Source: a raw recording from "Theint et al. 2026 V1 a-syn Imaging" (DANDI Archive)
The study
Lewy body dementias involve alpha-synuclein aggregates in cortical neurons and impaired visual perception. Thy1-jRGECO1a mice were injected in primary visual cortex (V1) with alpha-synuclein pre-formed fibrils, which seed aggregates, or a control solution, then imaged awake through a cranial window over the following months.

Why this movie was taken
It is one of many recordings of spontaneous and visually evoked activity. Here mouse 14 (male, head-fixed) faces a black screen 7 months after injection, with no visual stimulus; whether it got fibrils or control is not stated. The plane is in upper V1; its depth is not given. jRGECO1a, a red calcium indicator, brightens when neurons and their processes fire; it does not show aggregates. Left: fluorescence. Right: rise above baseline (dF/F, 0 to +60%, against each pixel's 30th percentile in this clip), same field; faint flickering grain is photon noise. The clip is a 59.6 s excerpt (150 frames, 0.4 s apart, each averaging 4 raw frames at 10 Hz); 1.1 µm per pixel, each panel about 410 µm wide. Frames are rigidly aligned and smoothed; depth motion and bleaching are uncorrected. The picture may be rotated or mirrored.

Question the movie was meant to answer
What spontaneous activity occurs in this field, and how does cortical alpha-synuclein pathology affect such activity across mice?

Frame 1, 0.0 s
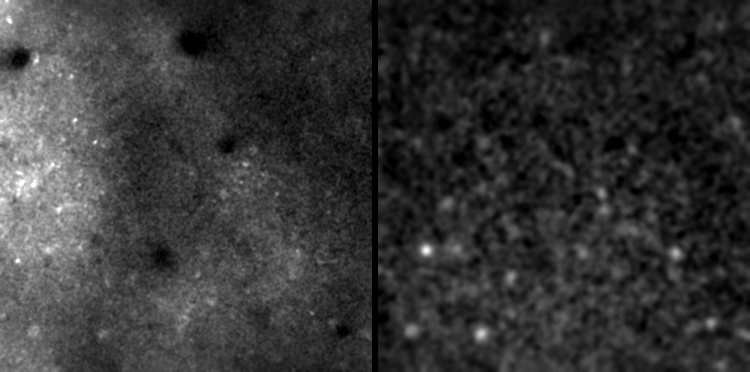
This is a slice of upper visual cortex in an awake mouse, where excitatory neurons sit in a dense mesh of dendrites and axons (neuropil) fed by blood vessels. When a neuron fires, calcium enters through voltage-gated channels and jRGECO1a brightens within tens of milliseconds, then fades as calcium is cleared. In visual cortex of Thy1-jRGECO1a lines the half-decay is only about 110–180 ms [PMC6181368], so a signal can be largely gone by the next frame here. With only a black screen to view, activity should come mainly from recurrent cortical and thalamic input, shaped by arousal and movement. Across mice, the experiment asks whether seeded alpha-synuclein pathology alters this ongoing firing; this animal's treatment is unknown.

At this moment a handful of neurons are active while the mesh around them is moderately raised. Compact spots, roughly 10–15 µm across and so probably cell bodies, stand well above their surroundings, the strongest beside a fainter neighbour. A faint short streak may be a dendrite, though noise could produce it. The neuropil lies about 8% above its baseline for this clip, across the whole field though unevenly, so some shared input is probably already active; it is modest, and one frame cannot show whether it is a burst.

The raw fluorescence is mostly diffuse neuropil, with dark round gaps that are probably vessels, whose blood carries no indicator. Its small bright specks have no matching activity; most are probably indicator stored in lysosomes, as known for jRGECO1a [PMC4846379], or possibly lipofuscin, and cannot be read as aggregates.

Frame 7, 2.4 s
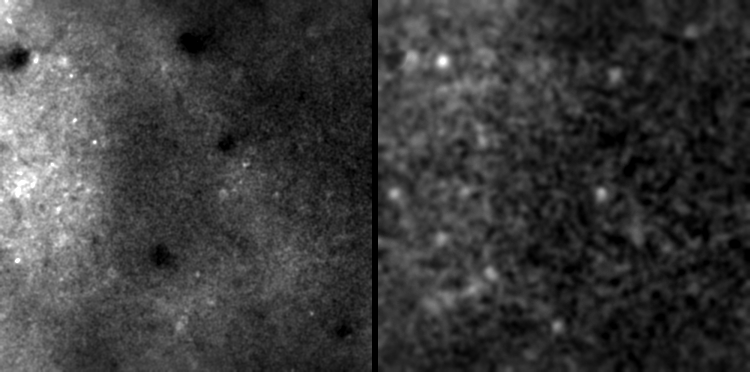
The network keeps firing sparsely, and the active neurons keep changing. Nearly all the cells bright at the start have dimmed, and others have taken their place. Two neurons about 50 µm apart brighten together at 0.4 s and are dim by 0.8 s. Toward the opposite edge, one neuron flashes at 1.2 s, then another about 40 µm away peaks at 1.6 s and fades over the next 0.8 s. The second forms a ring in the raw fluorescence, supporting the cell-body reading, since this indicator is largely kept out of the nucleus. These short transients fit single spikes or brief bursts followed by calcium clearance. One neuron stays bright from 0 to 0.8 s, so it probably fired repeatedly.

The neuropil moves in its own brief waves, rising to about 10% above baseline at 1.2 s and again at 2.4 s. The second wave is strongest on one side of the field, where a neuron near a vessel brightens strongly. The inert-looking specks do not brighten in proportion, so the wave is probably calcium in axons and dendrites, carrying shared local input perhaps linked to arousal or movement, rather than a change in excitation.

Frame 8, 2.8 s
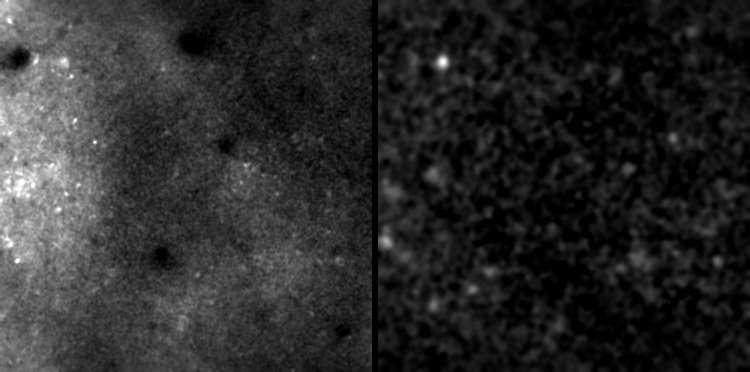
The shared rise in the neuropil lasts only a frame or so, while the neuron near the vessel becomes still brighter against its surroundings. The field falls from about 11% to about 4% above baseline in 0.4 s, yet the cell's excess over nearby tissue grows from about half to nearly three fifths of baseline. The cell's signal is therefore its own activity, not spill from the neuropil, and it probably fired again.

The neuropil's quick drop needs no movement of the tissue. With an indicator half-decay of 110–180 ms in these mouse lines [PMC6181368], a brief volley of shared input would be mostly cleared in one frame interval.

Elsewhere the sparse turnover continues. Two neurons active at 2.4 s, one mid-field, are now dim, and near the field edge one cell fades while another about 50 µm away brightens, also visible in the raw fluorescence. No population burst follows.

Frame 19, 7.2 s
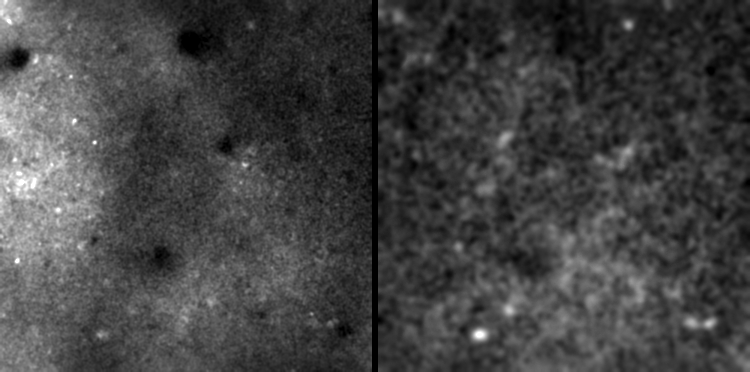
Individual neurons keep taking turns while the surrounding neuropil swings up and down together across the field, ending in a strong rise at 7.2 s. The neuron near the vessel has dimmed by 3.6 s, as expected once firing stops and calcium is cleared. Another cell flashes at 3.6 s and is gone by 4.4 s. One neuron shows faintly at 4.4 s, peaks at 5.2 s, is still bright at 5.6 s and is nearly gone by 6.0 s, so it probably fired repeatedly. A mid-field cluster beside a vessel is bright at both 3.6 and 7.2 s, possibly recurrent activity.

The neuropil falls about 6% below baseline at 4.4 s, climbs to about 9% above it at 5.2 s and falls to 9% below at 6.0 s. The inert-looking specks hardly change in these troughs, whereas weaker excitation would dim them too. The swings are therefore probably waves of shared input and local firing separated by brief quiet moments.

By 7.2 s the neuropil is about 14% above baseline, most on one side, alongside a strong soma and two spots near a vessel. Shared input, perhaps during arousal, could recruit both. The neuropil around another vessel rises less, which leaves that vessel looking wide and dark.

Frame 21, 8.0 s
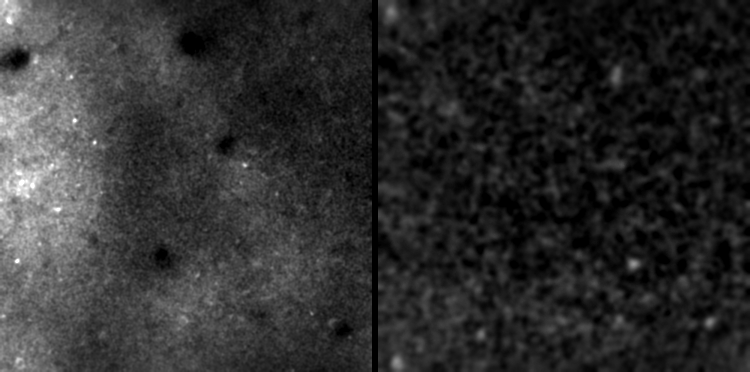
The broad neuropil rise decays but has not ended, while a few neurons keep their own timing. The neuropil falls from about 14% above baseline at 7.2 s to 11% at 7.6 s and about 6% at 8.0 s, so the field is still somewhat active. This stepwise fall fits waning shared input followed by calcium clearance. The vessels keep the same width within error, and the inert-looking specks keep their brightness, so nothing here calls for a shift in depth. One straight-edged patch at 7.6 s is probably a processing artefact, not a cortical domain.

The strong soma stays bright through 7.6 s and is faint by 8.0 s, consistent with firing that stopped and calcium being cleared. Of the two spots near a vessel, one is gone by 8.0 s and the other is dimmer but still active. The mid-field cluster was already faint at 7.6 s.

Three other spots stand out at 8.0 s, probably newly firing cells; one, at the field's corner, also shows in raw fluorescence.

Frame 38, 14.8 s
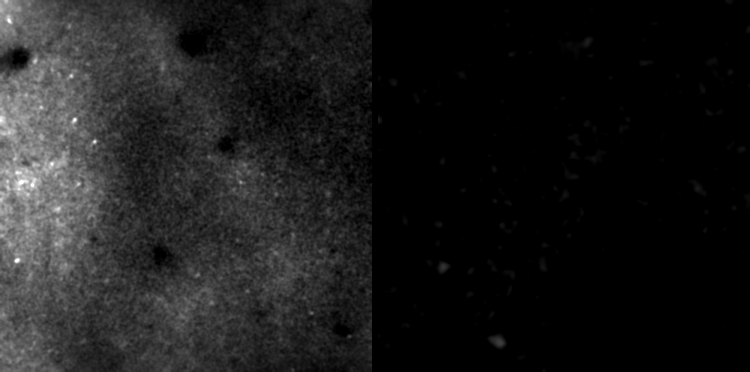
The network passes through another shared rise, then the neuropil across the whole field falls below baseline. It drops to about baseline or just below by 9.2 s, begins to brighten on one side at 11.2 s, and by 12.4 s is about 11% above baseline, most strongly on the opposite side, together with several probable somata. A second rise at 13.2 s has mostly subsided by 13.6 s but lingers on that side. Shared recurrent input, perhaps with arousal, plausibly recruited these cells and their processes.

One neuron is bright at 10.4 s, not distinct at 11.2 or 12.4 s, and bright again at 13.6 s, also in raw fluorescence. The same site was active at 3.6 and 8.8 s, so one neuron probably fires every few seconds.

At 14.8 s the neuropil is about 7% below baseline and only two compact spots remain, probably active cells. The inert-looking specks, taken together, are as bright as before. Dimmer excitation would have lowered them too, so the drop is probably a real, brief quieting of input and firing, although one moment cannot exclude a small movement.

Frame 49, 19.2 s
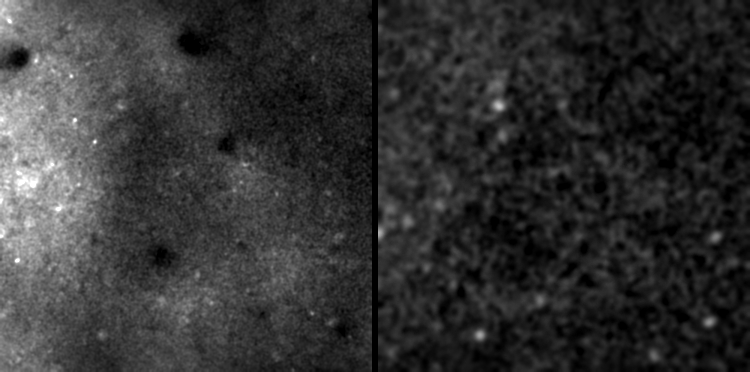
The cortex returns from the shared quiet moment to sparse firing, with a different small set of neurons active every second or so. The trough lasts through 15.2 s, and by 15.6 s the neuropil is about 5% above baseline. The two cells bright at 14.8 s are no longer distinct by then. One neuron near the field edge shows faintly at 16.4 s, brightens at 16.8 s and is gone by 17.6 s, as does a corner neuron that is also visible in raw fluorescence. By 17.6 s at least five others on the same side are bright, plausibly a loosely co-active group, including the neuron that fired at 10.4 and 13.6 s. Nearly all have faded by 18.4 s. These short episodes fit brief spiking followed by calcium clearance. Another edge neuron is bright at 18.4 s and still faintly visible at 19.2 s.

Background fluorescence only returns to baseline at 16.4 s and slips about 3% below it at 18.4 s, with recovery within 0.4 to 0.8 s. Single cells stay bright through these lulls, so their firing is partly independent of the shared input. At 19.2 s neuropil rises about 7%, mainly on one side, while several scattered cells light up. Shared input is possible, but there is no large population burst.

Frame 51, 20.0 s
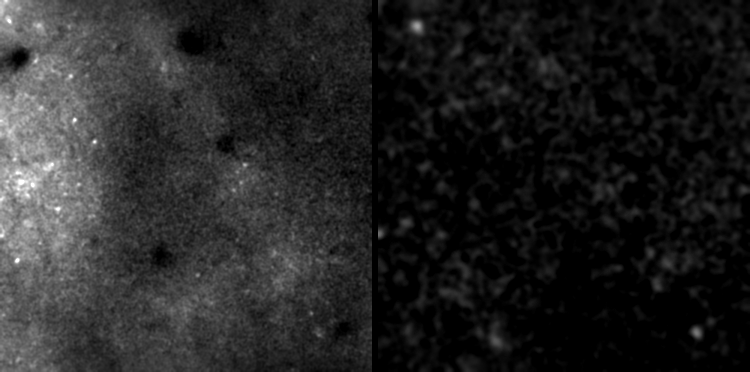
The network keeps firing in brief turns while the neuropil rise subsides. One neuron on the side where neuropil was raised is faint at 19.2 s, flares at 19.6 s in raw fluorescence too, and has largely lost its signal by 20.0 s. That fits a short burst followed by calcium clearance, which is fast enough in these mice to empty a cell's signal in one frame interval.

Beside a vessel on the opposite side, two spots about 15 µm apart change over: one is active at 19.2 s, both at 19.6 s, and only the second at 20.0 s. They are probably neighbouring neurons firing in succession, which alone does not show that one drives the other. The first was also active from 7.2 to 8.0 s. A neuron near a corner also brightens at 20.0 s, in raw fluorescence too.

Neuropil lingers on one side at 19.6 s, then settles to about baseline by 20.0 s. Because some cells stay bright and the inert-looking specks do not dim, this is more likely shared input waning than the tissue moving or excitation weakening.

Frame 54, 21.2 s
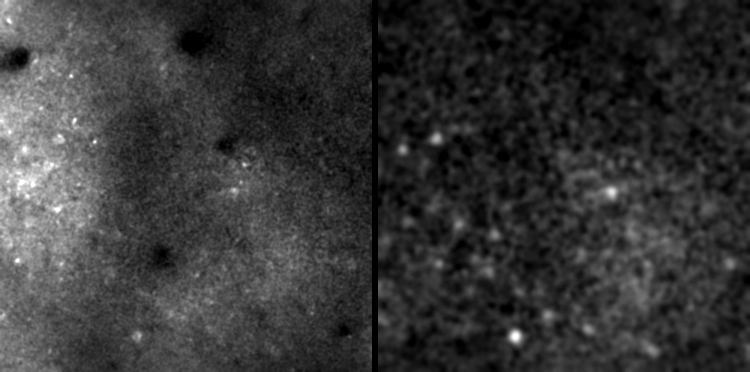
The network comes out of a deep, brief quiet moment into one of its busiest moments so far. At 20.4 s the neuropil lies about 9% below baseline, by 20.8 s it is 3% above and by 21.2 s 8% above. The inert-looking specks stay as bright at 20.4 s as at other times, so the excitation has not weakened; input and firing probably paused together and then resumed.

One neuron is strongly bright at 20.8 and 21.2 s, forming a compact soma in raw fluorescence. It had no signal above its surroundings at 20.4 s, so it began firing as the neuropil recovered, and probably fired a burst or repeatedly. A neighbour about 20 µm away was fainter at 20.0 and 20.4 s, so these are probably two cells. Two neurons near one edge show at 20.8 s and are more distinct at 21.2 s.

By 21.2 s neuropil has risen most on the opposite side, a mid-field neuron near a vessel brightens with it, and about eight cells in all are at their peaks. Shared input reaching both the processes and these cells is the likeliest cause.

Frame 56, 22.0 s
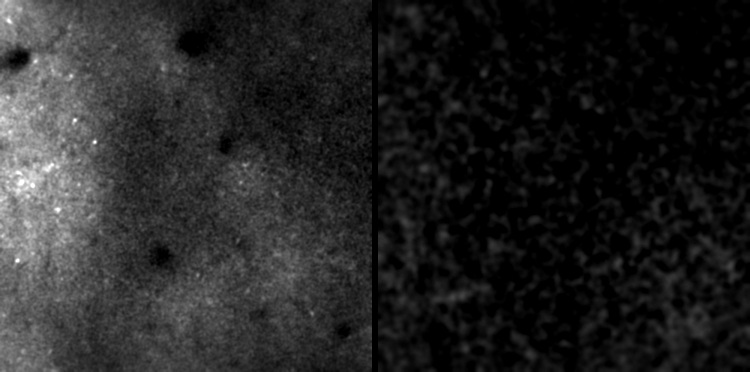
The co-active neurons fall quiet before the neuropil does. By 21.6 s nearly every cell active at 21.2 s has dimmed, although the neuropil is still about 8% above baseline. The strongly bright soma drops to under a third of its signal and then to a trace at 22.0 s, and the mid-field neuron is gone by 21.6 s. Falls this fast are expected in these mice, where the half-decay is about 110–180 ms [PMC6181368], so each cell probably just stopped firing.

By 22.0 s the neuropil has returned to about baseline, not below it, and no cell stands out. Axons and dendrites from cells outside the plane also contribute to the neuropil, which may be why it outlasts the local cell bodies. The tissue itself looks the same: the mid-field vessel keeps its usual width, a thin dark branch beside a corner vessel is visible as in other frames, and the inert-looking specks keep their brightness. A shift of the plane is therefore not needed to explain the loss; firing in this field has probably lapsed for a moment.

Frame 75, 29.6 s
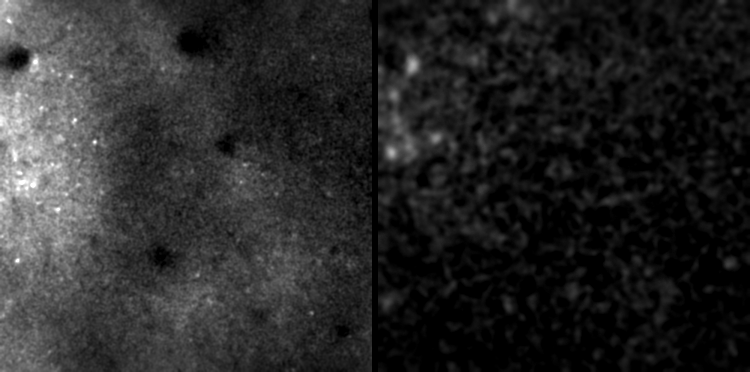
A local group of neurons becomes active together by the end of this interval, after several seconds of sparse firing and a deep shared trough. By 23.2 s one neuron is strongly bright, in raw fluorescence too, with weaker cells on the opposite side. The same site was active from 0.0 to 0.8 s and at 7.2, 7.6 and 19.2 s, so this neuron recurs. It is dim by 24.4 s, consistent with brief firing and calcium clearance. Background falls on one side at 25.6 s, reaches about 8% below baseline everywhere at 26.0 s, rebounds within 0.4 s and sags again by 27.2 s. The bright specks show no matching dimming, so these are probably brief pauses in shared input.

At 28.4 s a few cells are active along one side. By 29.6 s they have given way to about five other spots within roughly 100 µm, near the corner vessel, amid locally raised neuropil. Shared local input or recurrent excitation could recruit such a group, though it is small enough to arise by chance. The strongest spot overlies a pre-existing speck, which could be stored indicator within that active cell. The vessels keep their width, so refocusing is unlikely to have produced the group.

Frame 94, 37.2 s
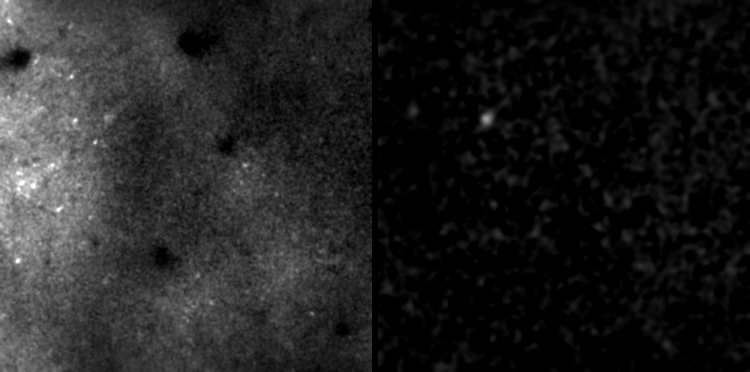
Sparse firing continues between two deep shared troughs, and it ends with one neuron firing clearly. The local group of 29.6 s is no longer distinct by 30.8 s, after the neuropil has lain 6–8% below baseline for three frames from 30.0 s. At 32.0 s neuropil is broadly raised by about 8%, and a separate neuron is bright in raw fluorescence too. The rise wanes slowly, the field falls to about 9% below baseline at 34.8 s and rises by 36.0 s, when two neurons on the opposite side are active. The inert-looking specks do not follow these swings, so they are more likely pauses and returns of shared input than movement or changing excitation.

At 37.2 s one compact soma is strongly bright while the surrounding neuropil is at about baseline, so the signal is probably its own spiking. No process attached to it stands out from the noise. Faint spots lay at this site and about 30 µm away at 33.6 s; the second was brighter at 36.0 s, suggesting that both neighbours fire intermittently.

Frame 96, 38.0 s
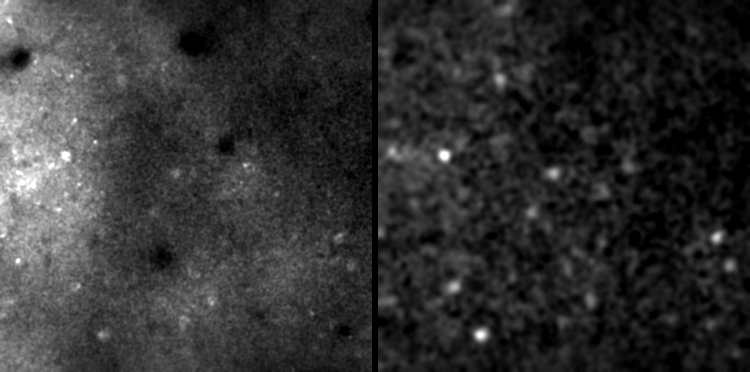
Many scattered neurons fire within the same fraction of a second, one of the most populous moments so far. At 37.6 s the neuropil recovers almost everywhere and several compact spots show faintly. By 38.0 s at least eight spots stand out, the strongest on opposite sides of the field, and most are also visible in raw fluorescence, so they are probably somata. The neuropil holds at about 7% above baseline as they brighten. Loosely co-active firing driven by shared input or arousal is therefore likely. They are too scattered to suggest one local cluster. One of the strongest lies where a neuron was active at 0.0, 7.2 and 23.2 s, so a familiar cell is taking part.

The soma bright at 37.2 s is gone by 37.6 s, which matches the fast calcium clearance expected in these mice. The bright specks keep their brightness, and the vessels and the thin branch keep their usual appearance, so there is no sign that a new depth has come into view.

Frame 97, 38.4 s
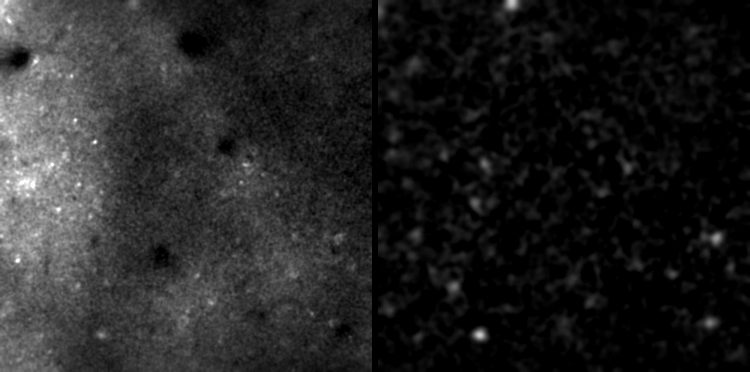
The group of co-active neurons breaks up as the neuropil returns to baseline. The shared signal falls from about 7% above baseline to about baseline within 0.4 s. One of the strongest somata of 38.0 s, on the brighter side, is reduced to a faint trace and is lost from the raw fluorescence, and the mid-field and upper cells disappear too. Three others in the lower half and near one edge remain active, the brightest barely reduced. So this is not the near-total loss seen at 21.6–22.0 s.

The mixture fits neurons that stopped firing at different times. A cell that fell silent just after the last frame would lose most of its calcium signal in 0.4 s, while one that kept spiking would hold it. The specks and vessels are essentially unchanged, so a shift of the plane is not needed.

Against the quieter background, a cell at the field's edge brightens, another appears near the corner vessel, and one lights up beside the lower vessel near the edge. They are probably newly firing.

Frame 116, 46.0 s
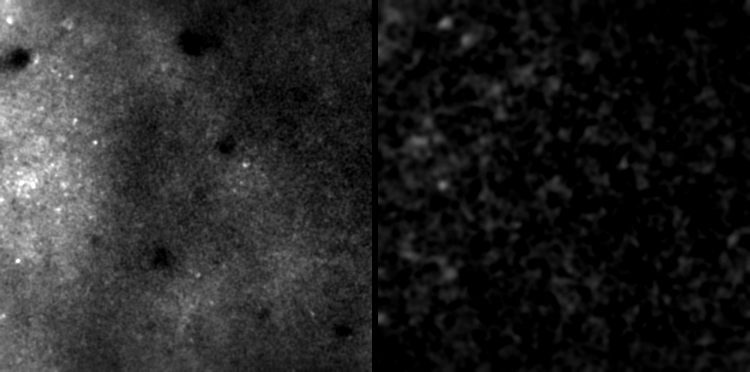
Firing stays sparse but includes two busy moments, and the neuropil then alternates rapidly between rises and quiet troughs. At 38.8 s at least seven neurons are active although the neuropil is only at baseline; the strongest, near one edge, was already bright at 38.0 and 38.4 s and has clearly fired again. At 39.6 s the neuron that flashed at 37.2 s is active once more. By 42.4 s the clearest cell lies near the edge, close to that strong neuron, and at 42.8 s four or five others fire together.

The neuropil falls about 7% below baseline at 43.2 s, rises 6% above it at 43.6 s, most on one side, falls again at 44.0 s and recovers by 44.8 s. These are separate waves, not one lingering rise, and probably reflect bouts of shared input. Within that side a short streak, about 35 µm long, appears at 43.6 s, is lost at 44.0 s, is brighter at one end at 44.8 s and shows faintly at 46.0 s. Its brighter end was also active at 20.8 and 21.2 s, so two neighbouring cells, repeatedly active, are more likely than one dendrite. A ring-shaped soma brightens at 44.8 s.

By 46.0 s the neuropil is back at about baseline, leaving a few weak spots.

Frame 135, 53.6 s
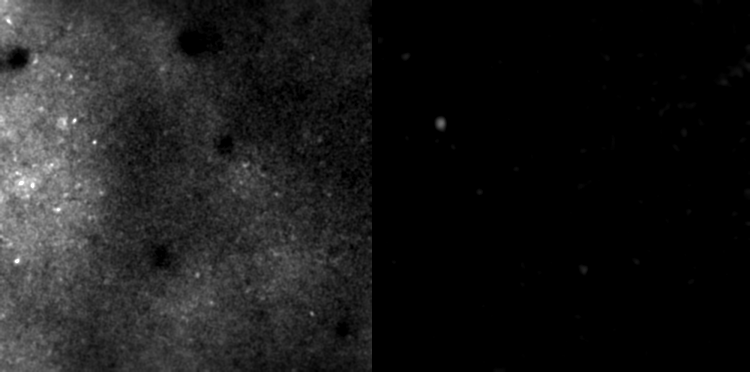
Sparse firing continues, with strong single-cell transients and two separate shared troughs. At 47.2 s neuropil rises in one corner alongside a few weak spots, but this has faded by 48.4 s. At 49.6 s a neuron about 35 µm from a vessel is strongly bright, in raw fluorescence too, and by 51.2 s it is no longer distinct. By then two somata roughly 200 µm apart are bright, one near the mid-field vessel; the other was already active at 50.8 s. Surrounding neuropil is only weakly raised, so these are probably separate bursts rather than a population event. Both are gone by 52.4 s, as calcium clearance would produce.

The neuropil lies about 5% below baseline at 52.4 s, rebounds above it at 52.8 s and falls to 8% below by 53.6 s. The inert-looking specks do not dim and the thin branch near the corner vessel keeps its contrast, so brief pauses in shared activity are likelier than a depth shift. One neuron, faint at 51.2 and 52.4 s, brightens by 53.6 s in raw fluorescence too. It is firing while the network around it is quiet, so its activity is partly independent of the shared input.

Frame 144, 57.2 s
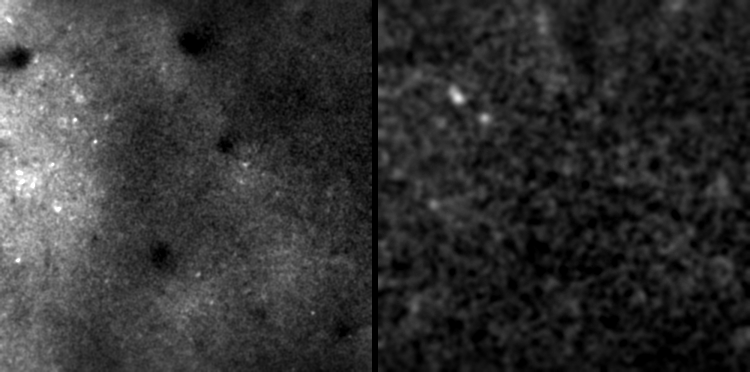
Sparse firing continues through two more field-wide troughs and ends with a pair of neurons active during a sudden neuropil rise. The neuron bright at 53.6 s is still visible at 54.0 s, disappears at 54.4 s while the neuropil is about 7% below baseline, returns at the same site by 54.8 s and fades at 55.2 s. The specks and the thin branch near the corner vessel look the same throughout, so it most likely stopped and fired again.

Several other probable somata take brief turns: three at 55.2 s, one between vessels at 56.0 s, and one near the field edge at 56.8 s, standing out although the background is low again. One of the three at 55.2 s lies where a neuron was bright at 32.0 s.

By 57.2 s neuropil has climbed almost everywhere, from about 6% below to 7% above baseline within 0.4 s. Two spots about 40 µm apart are bright, in raw fluorescence too, probably neighbouring neurons sharing input. The fainter one lies where a neuron fired at 37.2 and 39.6 s. Such a fast, field-wide return fits a volley of shared input arriving after a quiet moment.

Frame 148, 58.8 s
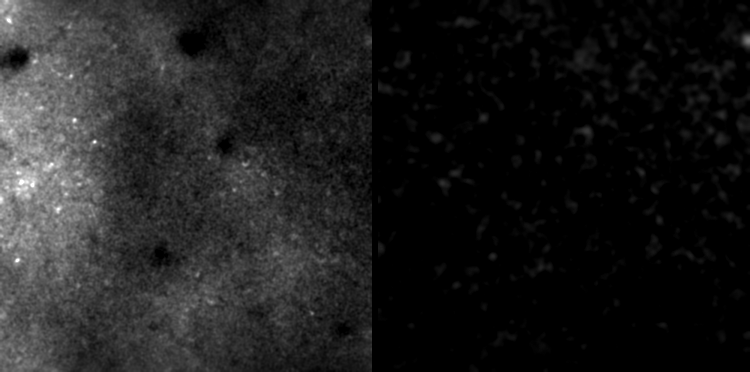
The recording nears its end as it has run throughout, with neurons firing briefly and sparsely while the neuropil rises and falls around them. The brighter neuron of the pair dims in steps from 57.2 to 58.0 s and is no longer distinct at 58.4 s, although the neuropil has recovered by then. The shared decline alone therefore does not explain its loss, and its gradual fall fits calcium clearance as a burst tails off. Its partner fades similarly but still shows at 58.4 s beside a new faint spot, so it may have fired again. At least two other probable cells peak at 57.6 s, one overlying a speck in raw fluorescence, and have weakened by 58.0 s.

The neuropil returns to baseline at 58.0 s, rises about 5% above it at 58.4 s and falls about 4% below it by 58.8 s. Vessels barely change and the inert-looking specks do not dim, so brief swings in shared input are likelier than a depth shift or changing excitation. One spot at the field edge stands out at 58.8 s, probably an active neuron. One animal of unknown treatment cannot show an effect of alpha-synuclein.

